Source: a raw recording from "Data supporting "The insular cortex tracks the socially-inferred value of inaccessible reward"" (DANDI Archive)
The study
Male mice learned that a cue predicts chocolate milkshake. On separate days the cue came with the reward out of their reach while three, one or no other mice could get it. Each session was followed by innocuous and painful stimuli. The authors ask how the insula represents a reward only others can reach, and whether exclusion changes responses to pain.

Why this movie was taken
It is one of many recordings, not chosen for what it shows, and may be uneventful. It is a touch and pain test after a tone-only control session (cue plays, no mouse can reach the milkshake). Awake wild-type C57BL/6J male Cage20-M2, intermediate rank; anterior insular cortex, one-photon miniscope through a GRIN lens. GCaMP7f brightens when neurons are active. Left: fluorescence. Right: dF/F of the same field, against each pixel's 25th percentile in the clip (black -3.9%, white +49.2%). The clip covers 0 to 59.67 s, 180 frames about 0.33 s apart, each averaging 5 raw frames, from 15.8 min into a 21 min recording. An unspecified event is logged at 12.7 s and hot water at 14.8 s; times may be approximate. Scale not recorded. Stored motion-corrected, 8-bit and apparently spatially filtered: dF/F is only relative, dark halos may be artefacts. Bleaching uncorrected; picture may be rotated or mirrored.

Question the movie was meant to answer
Does activity in this field change around the hot-water stimulus, and if so, where and when?

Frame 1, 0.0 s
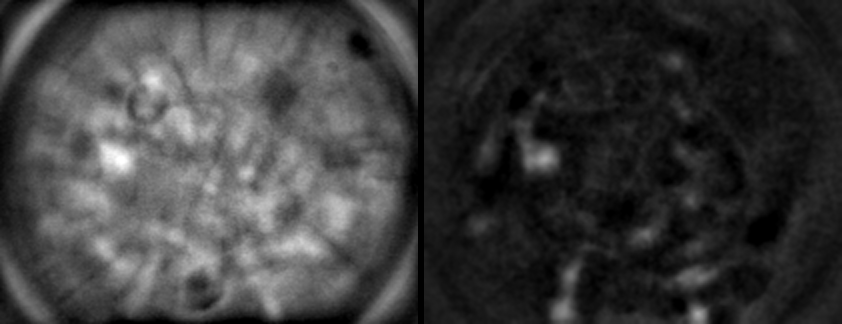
The anterior insula of this awake mouse is spontaneously active before the hot water: a few neurons or small groups already hold raised calcium while most of the field sits near baseline. The strongest signals are a compact patch that is also bright in raw fluorescence and elongated patches near one lens edge. The elongated ones could be dendrites, neighbouring cells blurred together or lens-edge distortion. Because baseline is each pixel's 25th percentile, these cells are above their own quieter level, but one frame cannot show whether they are rising or decaying.

The insula receives thalamic input about temperature, pain and body state, and exchanges signals with amygdala and prefrontal cortex. When a neuron fires, calcium enters through voltage-gated channels and GCaMP7f brightens. It fades within about a second after a few spikes, but possibly over several seconds after strong bursts or where calcium clears slowly. The dark branching lines are probably blood vessels, which absorb light, and out-of-focus neuropil adds the diffuse glow.

Hot water should excite heat-sensitive nociceptors, whose signals reach the insula through spinal cord and thalamus. Heat could recruit a sparse subset, raise the whole network or suppress cells. Touch, arousal and withdrawal movement could do the same, so these already active cells set the comparison.

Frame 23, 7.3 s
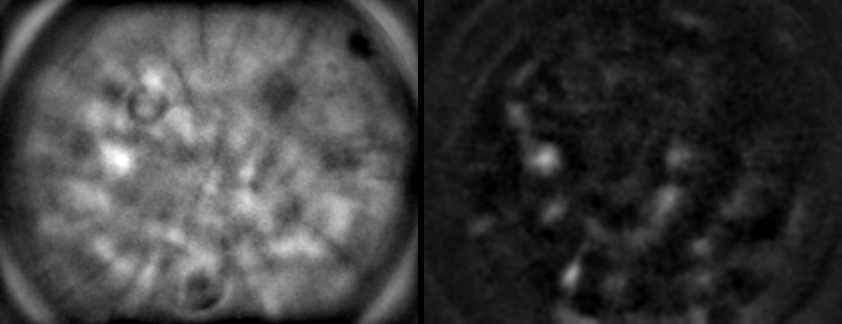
The insular network is changing which neurons are active on its own, more than 5 s before the first logged event. The compact patch that was strong at the start faded until about 5.5 s, then rose again by 7.3 s. The inner part of the elongated patch near the lens edge followed a similar course while its edge end kept fading, so the two are probably separate. A thin line leading from the inner part was visible with it near 1 s and again at 7.3 s, which favours a dendrite, though a vessel border shifting with movement could look alike. A patch near the opposite side of the compact one peaked near 1.3 s and then declined.

From about 5.3 s, a central elongated group, a source on the far flank of the compact patch and smaller neighbours also brightened. Separate groups rising within about two seconds suggests shared input, perhaps from arousal or movement, although neuropil could blur signals together. The multi-second fading could reflect dwindling firing or simply slow calcium clearance, so onsets are better evidence of firing than fades. Hot-water responses must therefore exceed these spontaneous, partly coordinated swings.

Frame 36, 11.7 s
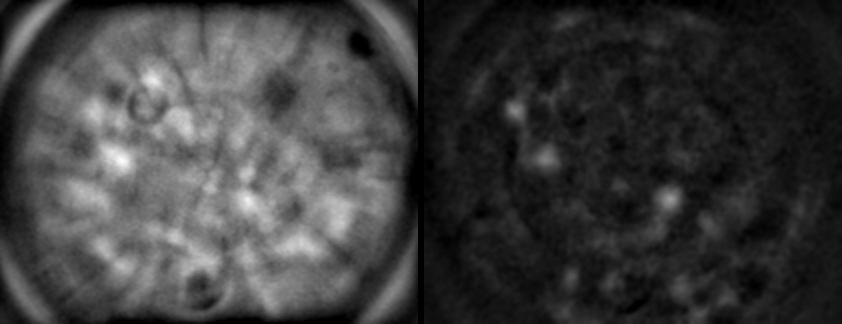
The shared activity of 7.3 s is breaking up, and single neurons now follow separate courses, still before the first logged event. The lens-edge elongated patch, the upper central patch and several small neighbours dim from about 8 s and are faint by 11.7 s. The compact patch stays strong until about 9.3 s, then fades, while its neighbour nearer the lens edge is strong by 8.7 s and still visible at the end.

Between 9.3 and 10.3 s, one round spot brightens sharply at the end of the central elongated group, then dims slowly. That fast rise and compact shape fit a burst of spikes in one cell body, with the elongated glow behind it probably coming from other cells or neuropil. Because its neighbours are fading, this burst probably reflects input or excitability particular to that cell rather than a network-wide drive.

A source beside the bursting cell starts rising at about 10.3 s, and an elongated one near the lower lens edge at about 11 s. Each reaches about 12% by 11.7 s. The bright set is sparser than at 7.3 s, but new recruitment is already under way without hot water or any logged event.

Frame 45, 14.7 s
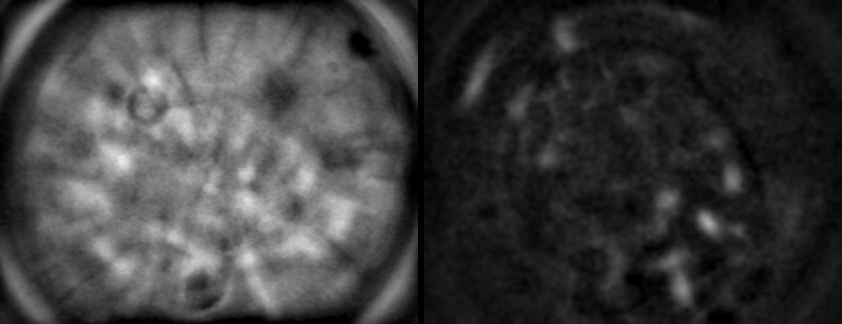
Insular neurons are being recruited one after another before the logged hot water at 14.8 s, so this is not yet clearly a heat response. The elongated source near the lower lens edge, already rising at 11.7 s, peaks at 13.3-14.0 s and begins to dim by 14.7 s as a source adjoining it brightens. An outer elongated patch at the opposite edge, nearly silent at 10.7 s, climbs until about 14 s and then holds. The source beside the earlier bursting neuron steepens from about 13 s and becomes the strongest. Its own neighbour nearer the edge rises faintly at 13.0 s, and at least three more sources climb between 12.7 and 14.7 s.

Meanwhile, the bursting neuron, the compact patch and its neighbour fade, so the active set is being replaced rather than the whole field rising. These onsets, spread over about three seconds, suggest different inputs or thresholds rather than one synchronous volley. Their number is similar to the spontaneous wave at 5-7 s. The unspecified event at 12.7 s, perhaps handling or the experimenter's approach, could contribute through touch, arousal or anticipation, but the earliest rises precede it by over a second and spontaneous turnover remains possible. The pre-heat baseline is therefore already shifting.

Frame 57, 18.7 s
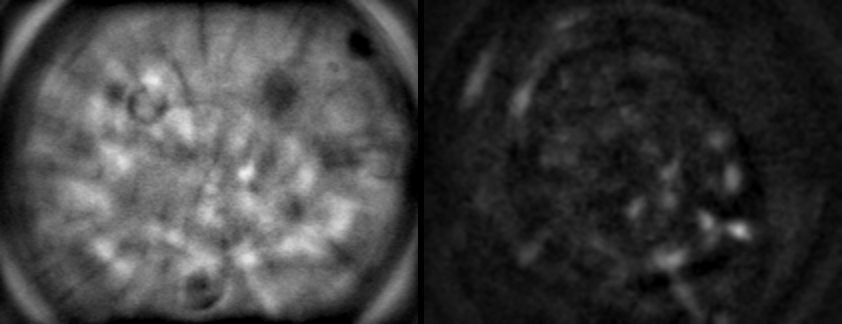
One central insular neuron becomes active just after the logged hot water, while the rest of the field shows no shared rise. A pointed source above the central patch starts rising at about 15.0 s and peaks near 16.0 s, also brightening in raw fluorescence, then fades slowly. Further out, the neighbour of the strongest source is less clean: it first rose at 13.0 s, was climbing again by 14.7 s, and continues in steps to 18.7 s. Those repeated steps suggest continued firing rather than one brief burst, begun before the heat.

The strongest source peaks near 15.3 s and declines, and the elongated lower-edge source fades while the source adjoining it, visible since about 14 s, stays active. An oval lens-edge source that rose before the heat gains a second step at 16.5-17 s, and a small source near the opposite edge brightens again at 16.3-16.7 s. A separate central one emerges only at about 18-18.7 s.

Nociceptive input could reach the insula within a second, so the pointed source is the best candidate heat response. However, event timing is approximate, and touch, withdrawal or arousal could drive it too. The staggered onsets resemble the earlier turnover, so one trial cannot establish heat selectivity.

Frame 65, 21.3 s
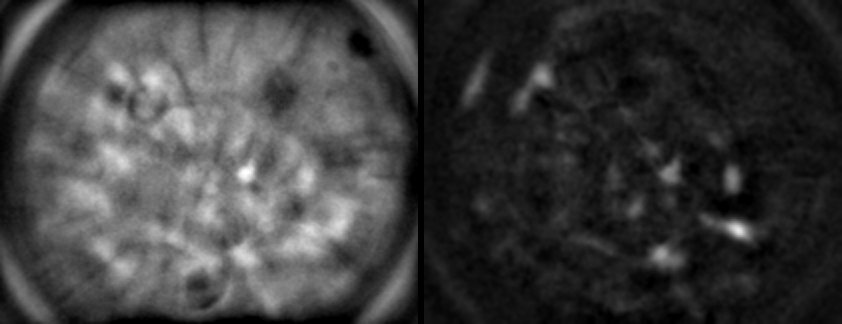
About 4 to 6.5 s after the logged hot water, insular activity is still sparse and keeps changing hands, with no field-wide rise. The pointed central source, a candidate heat responder, fades until about 20.5 s, then rises again by 21.0-21.3 s in both dF/F and raw fluorescence. This renewed calcium entry probably reflects further spikes. Its near neighbour dims meanwhile, so the drive is local.

The brightest lens-edge source climbs in steps to about 20.3 s, which fits continued firing. A tapered extension appears on its inner side from 19.7 s as the round source there fades. It could be a dendrite filling with calcium or another cell blurred into the source. At the opposite edge, a cell or small group rises steadily from about 19.3 s. It sits at the tip of a second elongated patch, which lies inward of the outer one that rose before the heat.

Lingering pain, licking or arousal could drive these late rises, but similar spontaneous turnover preceded the heat, and their delay makes a direct response to heat onset less likely.

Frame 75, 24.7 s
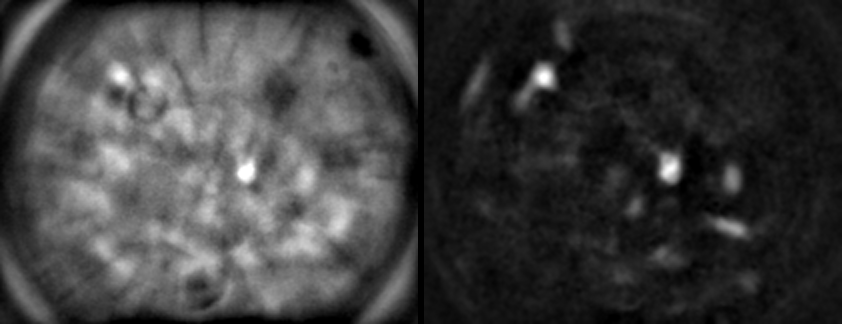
Two insular neurons or small groups now dominate, 6.5-10 s after the logged hot water. The pointed central source climbs from 21.3 s to a plateau at about 23-24 s, also brightening in raw fluorescence. A rise over two seconds suggests sustained or repeated firing. It is centred on the same spot as the rise at 16 s, so this is probably the same cell. Its tapering process, clearest at 22.3-24.0 s, fits a pyramidal neuron's dendrite. From 23.3 s the upper end of the body brightens strongly while the lower end starts to dim, so a close neighbour has probably joined in.

At the opposite edge, the cell at the tip of the inner elongated patch keeps brightening to 24.7 s, and a source nearby that was active around 14-17 s returns faintly at about 23.7 s. The tapered lens-edge source dims at its outer end, but its inner extension roughly doubles between 21.7 and 22.7 s before fading, which favours a second cell over a dendrite of the first. The lower group declines. A small central source brightens briefly at 22.0-22.3 s, when vessel-like lines suggest tissue movement, so it is less secure.

Such selective, delayed firing could reflect lingering pain, arousal or recovery behaviour, or ongoing turnover.

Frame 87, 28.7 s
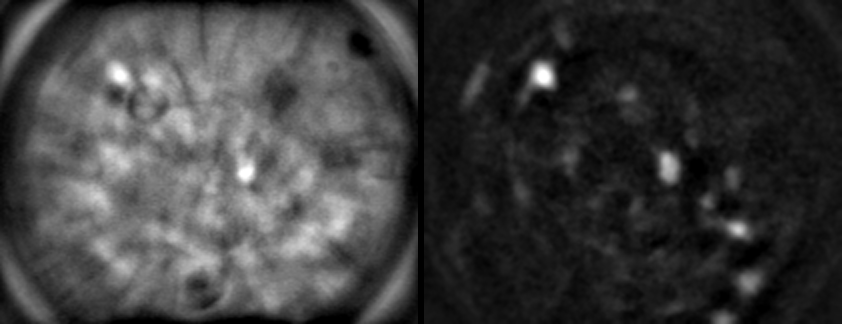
Insular activity remains sparse 10-14 s after the logged hot water and is moving toward the lens edge opposite the elongated patches. The cell at the inner patch's tip exceeds the display range throughout, but its unclipped edges brighten until about 27 s and then begin to fade, so firing probably continued to about then.

The pointed central source dims slowly, but its upper end brightens again at 27.7-28.0 s while the lower end does not. This separate event supports the neighbour I suspected at 24.7 s over one cell alone. Nearer the edge, a bar-like source becomes a compact bright spot at its outer end by 26.7 s, peaking near 28.0 s as its inner part fades. A soma and its own dendrite would usually brighten together, so these are probably two cells. Two outer sources rise from about 27.3 s, while the oval source beside the central one fades.

Smaller recruits also appear: an upper central source from about 26.7 s, a cell beside the pointed source from 27.7 s and one inward of the bar by 28.3 s. This staggered, late recruitment resembles the pre-heat turnover, so lingering pain, arousal or recovery behaviour remain guesses.

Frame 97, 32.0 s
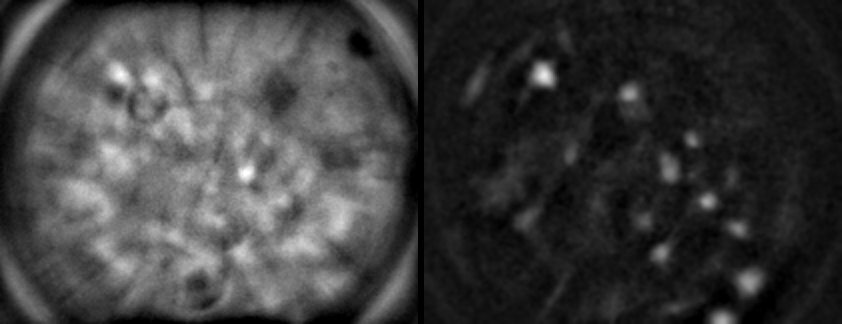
Insular activity spreads over more neurons 14-17 s after the logged hot water, each at modest strength, as the earlier dominant sources weaken. The pointed central source and the cell at the tip of the inner elongated patch dim gradually over three seconds. That could be tapering firing or slow calcium clearance after it stopped, because most strong signals in this field fade at a similar pace.

Around the central source, small cell-like sources join in turn: one brightens by 29.3 s, a blurrier one by about 29.7 s, and another emerges at 30.3 s and climbs to 32.0 s at the site of the earlier lower group. The compact cell inward of the former bar strengthens in steps from 30.0 s to a peak near 31.3 s, while both parts of the bar keep fading, so it is a third source there. The upper central source also rises, while the two outer lens-edge sources stay active.

These staggered onsets suggest cell-specific input rather than a shared volley. Recovery behaviour or arousal could contribute, but ongoing turnover explains them equally well. Thin lines and a diffuse haze from 31.7 s may reflect tissue movement, so I would not call them dendrites.

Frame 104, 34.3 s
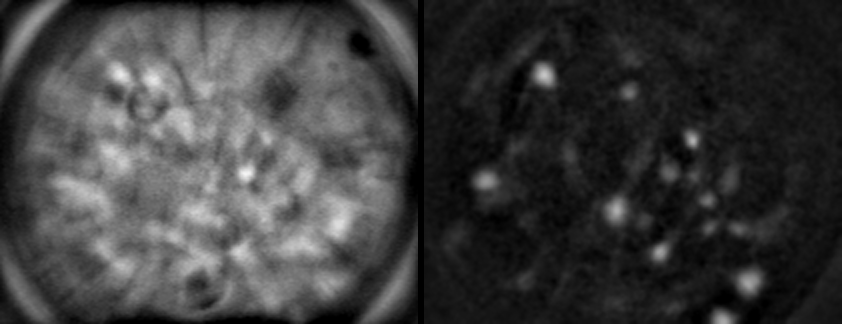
Two previously quiet insular neurons or small groups switch on one after the other, 17-19.5 s after the logged hot water, as several earlier sources keep fading. On the elongated patches' side of the field, a compact source emerges by 32.3 s, peaks near 33.3 s and is already declining by 34.3 s, as after a burst of about a second. Nearer the centre, another appears faintly at about 33.0 s and is still climbing steeply at 34.3 s, as expected if spikes keep adding calcium. A small source beside the pointed central one also strengthens late.

The pointed source, the upper central source and a small neighbour dim, while the cell at the inner patch's tip declines only slowly and the outer lens-edge pair persists. Part of the haze at 32.0 s lay where the first new source emerged, so it may have been early cell or neuropil activity rather than movement alone.

The total stays sparse while its members change, so ongoing turnover fits better than a late heat volley, although recovery behaviour could contribute.

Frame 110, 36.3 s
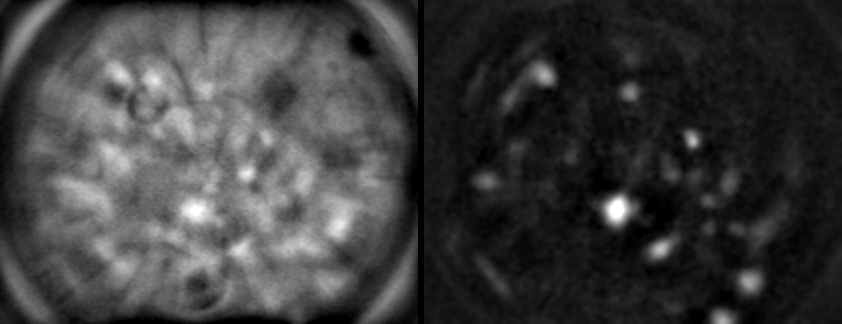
One insular neuron or tight group now dominates the field, 19.5-21.5 s after the logged hot water. The near-centre source that appeared at about 33.0 s climbs past the top of the display range by 35.7 s and brightens in raw fluorescence too. Its roughly three-second climb suggests repeated or accelerating firing that adds calcium faster than it is cleared. A faint line leading away does not brighten with it, so it is probably not its dendrite. The surrounding darkening may be a filtering artefact, not inhibition.

The inner elongated patch reactivates from 35.3 s while the cell at its tip dims slightly, supporting separate sources. A streak near the lower lens edge also emerges from about 35.0 s, and the source between the dominant cell and the outer lens-edge pair strengthens and broadens. The compact source that switched on at about 32.3 s keeps fading.

The outer pair changes little. This selective, late recruitment still fits ongoing turnover better than a heat-locked response.

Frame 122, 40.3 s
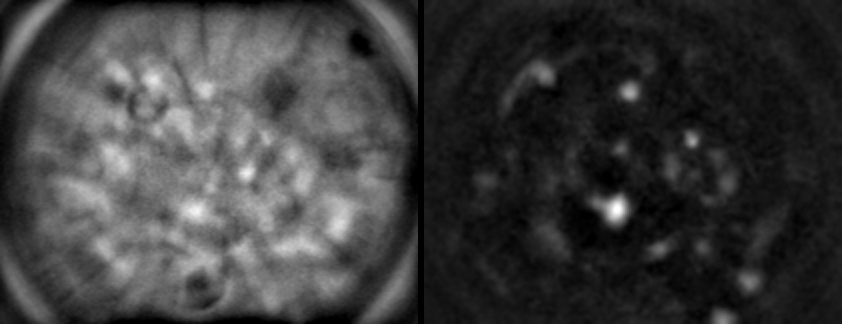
One insular neuron or tight group still dominates 21.5-25.5 s after the logged hot water, while most of the network around it quiets. The dominant source stays above the display range until about 40 s, but its unclipped edges peak near 37 s and lose about a quarter by 40.3 s. Its firing therefore probably peaked by 37 s. The decline since could be tapering firing or slow calcium clearance alone. A small shoulder on its side brightens from about 39.3 s as the main body fades, which favours a neighbouring cell over its own dendrite.

The source between it and the outer lens-edge pair loses about half its signal, the pair dims more slowly, and the pointed central source stays faint. Against this decline, a new source inward of the outer pair switches on at 36.7-37.3 s and persists, the upper central source strengthens modestly and a small source below it emerges from about 37.7 s. A diffuse glow appears by 39.7 s, perhaps from deeper cells or neuropil. Curved lines at 38.3 s suggest brief tissue movement.

These opposing changes again fit turnover, with no sign of a delayed network-wide heat response.

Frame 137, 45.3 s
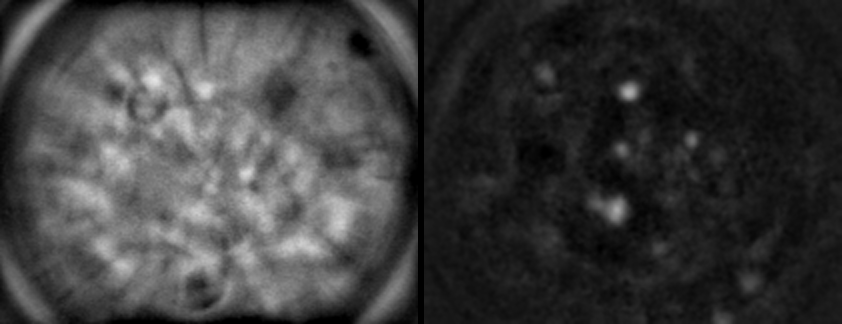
Insular activity drains from most of the field 25.5-30.5 s after the logged hot water, leaving a few neurons active. The dominant source loses about two fifths of its signal over five seconds in both views. Other strong cells in this field fade at a similar pace, so slow calcium clearance may suffice, although weak continued firing is possible. Its shoulder instead dips until about 43.3 s and brightens again by 44.3 s, further supporting a neighbouring cell.

The inner elongated patch brightens briefly near 41 s, then largely disappears by 43.7 s while its tip remains faintly active, again separating the two. The source between the dominant cell and the outer lens-edge pair also revives briefly near 41 s before fading, and the pair itself dims.

The upper central source instead dips until about 43.3 s and then strengthens, while the small source below it holds steady. This selectivity argues against bleaching or a uniform focus shift. Waning arousal or recovery could reduce shared drive, but spontaneous quieting, like that before the stimulus, is equally plausible.

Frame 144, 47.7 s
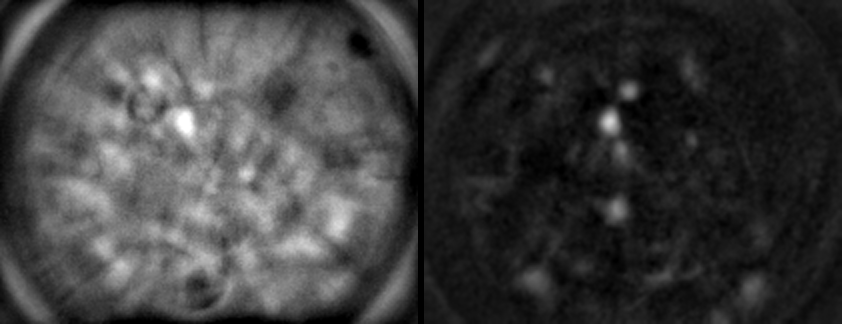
One neuron or tight group switches on between the upper central source and the small source below it, 30.5-33 s after the logged hot water. It is faint at 46.0 s, distinct by 46.7 s and still climbing at 47.7 s, and it stands out in raw fluorescence too. That steady rise over more than a second suggests repeated spikes adding calcium faster than it is cleared. The small source below it brightens modestly from about 47.3 s and gains a blurred tail, perhaps from shared local input, a process or scattered light from its brighter neighbour.

Meanwhile the upper central source dims and the formerly dominant source keeps fading. Its shoulder, which had just brightened again, now weakens faster than the main body, which further supports two cells. Two sources near the lower lens edge emerge from about 47.0 s, though thin lines at 47.7 s suggest some tissue movement.

The quieting at 45.3 s was therefore temporary. Such late, local recruitment again fits ongoing turnover rather than a heat-locked response.

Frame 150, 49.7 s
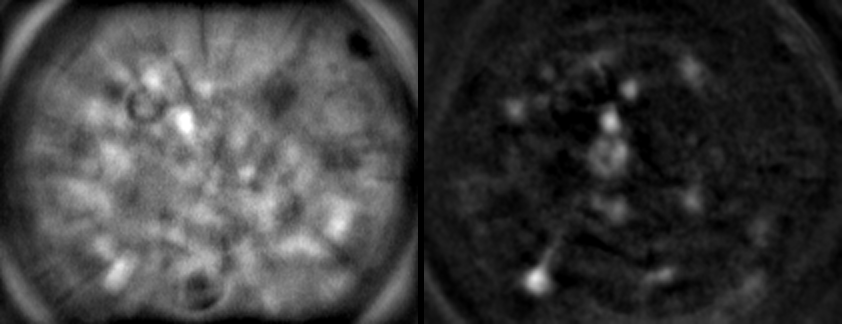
Several insular neurons or small groups are recruited in sequence 33-35 s after the logged hot water, while some active just before them decline. Near the lower lens edge, one of the sources that emerged at about 47.0 s keeps brightening in both views to 49.7 s, and a tapered extension toward the field's centre strengthens with it. Their joint rise favours a soma and proximal dendrite filling with calcium during repeated spiking, although the extension's sharper outline at 49.7 s coincides with shifting vessel-like lines that suggest movement.

The blurred tail noted at 47.7 s grows into a rounded, ring-like source by 49.0 s, so it was probably not merely scattered light. GCaMP exclusion from a nucleus could leave a dim centre, but the ring is much larger than neighbouring cell-like spots, so a defocused cell or a cluster is more likely.

Two further sources emerge at about 48.7-49.0 s, while the neuron that switched on at 46 s dims after about 48.0 s. This staggered handover again favours ongoing turnover over a heat-locked response.

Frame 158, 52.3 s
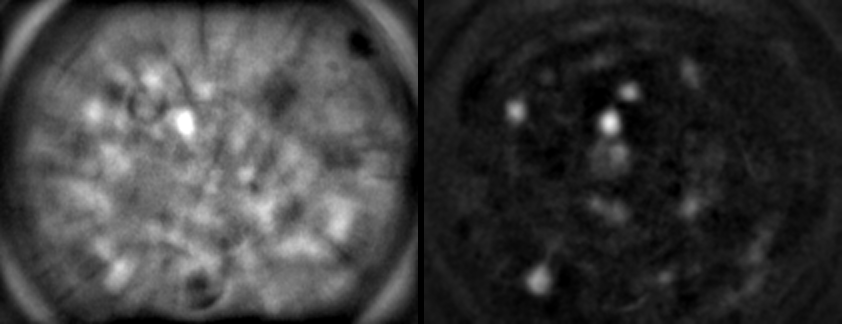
The neuron between the upper central source and the ring-like source fires again 35-37.5 s after the logged hot water, while recently recruited neighbours wind down. It fades slightly until about 51.3 s, then climbs to the strongest signal in the field by 52.3 s, also in raw fluorescence. This fits a second bout of spiking adding calcium before the first had fully cleared.

The ring-like source dims unevenly: one side stays bright as the rest fades. That side is where the small source below the upper central one had been since about 38 s, so a separate small neighbour overlapping one defocused cell explains it as well as a cluster would. Near the lower lens edge, the compact source and its extension dim together from about 50 s, supporting a soma and its dendrite.

Across the field, beside the earlier compact patch, a source that was also active at 8-11 s climbs from 49 s to a peak near 51.3 s and then begins to fade. This is a second bout at the same place. The upper central source changes little.

Each group keeps its own timing, again favouring turnover over a shared late heat response.

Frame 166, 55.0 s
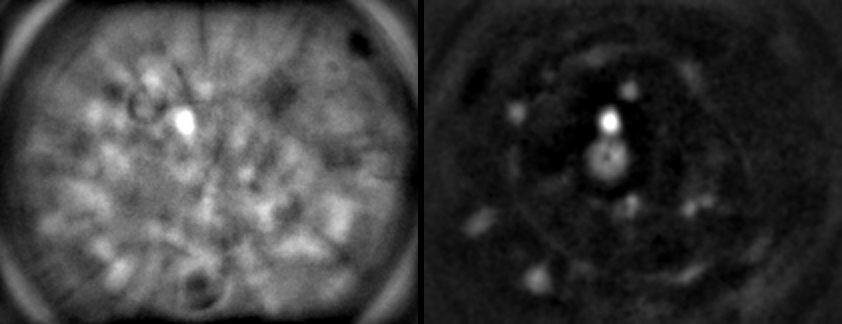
The neuron between the upper central source and the ring-like source keeps firing at the start of the interval 37.5-40 s after the logged hot water, and the ring-like source beside it reactivates. The neuron passes the top of the display range by about 52.7 s. Its unclipped edges peak near 54 s and have begun to dim by 55.0 s, so its strongest spiking was probably over by then although the centre looks constant.

The ring-like source starts rising at about 53.7 s and brightens around its whole circumference by 55.0 s. This shared rise favours one defocused cell, blurred into a ring by the lens, with a separate neighbour making one side brighter. Its later onset argues against mere light spill from the neuron.

Below the ring, activity passes from a blurred pair to a compact spot by 54.7 s, while an elongated source emerges near the lens edge, where one was also active near 1.3 s. The compact source across the field and the lower lens-edge soma dim. These separate timings still favour turnover over a heat-locked response.

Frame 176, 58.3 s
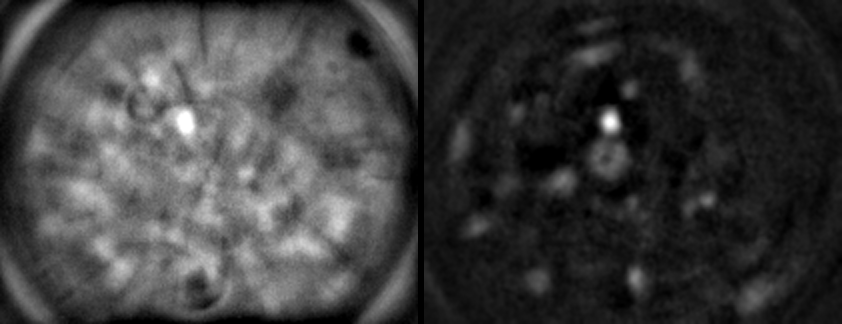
Insular activity passes to a new set of neurons 40-43.5 s after the logged hot water, while most of the previous set winds down. Between the ring-like source and the elongated lens-edge source, a cell or small group is faint at 56.7 s, strong by 57.3 s and past its peak by 58.3 s, which fits a short burst of spikes. The neuron above the ring still looks nearly constant because it is clipped. Its edges fade to about two thirds of their 54 s peak by 57 s and then level off, so some firing probably continues.

The ring fades over most of its circumference from about 56 s, but the side holding the small neighbour brightens again near 57 s before fading too, again fitting one defocused cell plus a separate source. The compact spot below it and the lower lens-edge soma also fade.

Several lens-edge sources strengthen from about 57 s, and another near the lower edge appears between 57.7 and 58.3 s. Shared arousal or movement could contribute, since curved lines at 56.7 s suggest tissue shift, but their staggered onsets still fit turnover rather than a heat-locked response.

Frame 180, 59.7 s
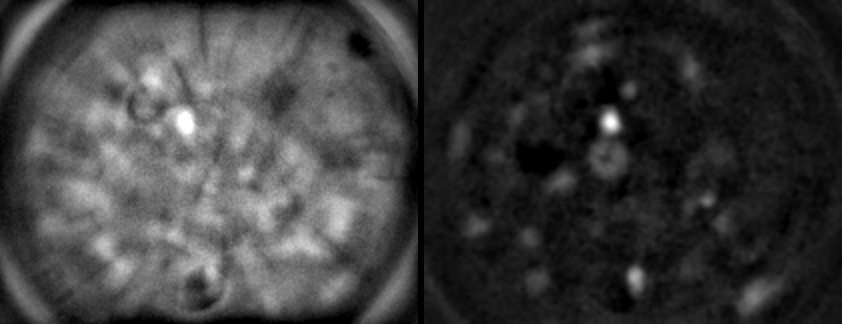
Insular activity is still changing hands 43.5-45 s after the logged hot water, with no shared rise as the clip ends. The neuron above the ring-like source stays near the top of the display range and its edges hold level, where passive fading over the last two seconds should have dimmed them, so it probably keeps spiking at a modest rate. The ring barely dims, but 1.4 s is too short to tell low-rate firing from slow calcium clearance. The briefly bursting cell beside it keeps fading, as does the elongated lens-edge source beyond.

A compact source near the lower lens edge strengthens until about 59.0 s and then holds. A small source beside the compact one across the field appears by 59.3 s, and another emerges toward the lens edge by 59.7 s, both still faint.

Over the whole clip, only the pointed central source first rose tightly after the logged heat, at about 15-16 s. The lens-edge source that also climbed then had begun by 13 s. Similar turnover before and long after it means this single trial cannot separate heat from touch, arousal or spontaneous firing.

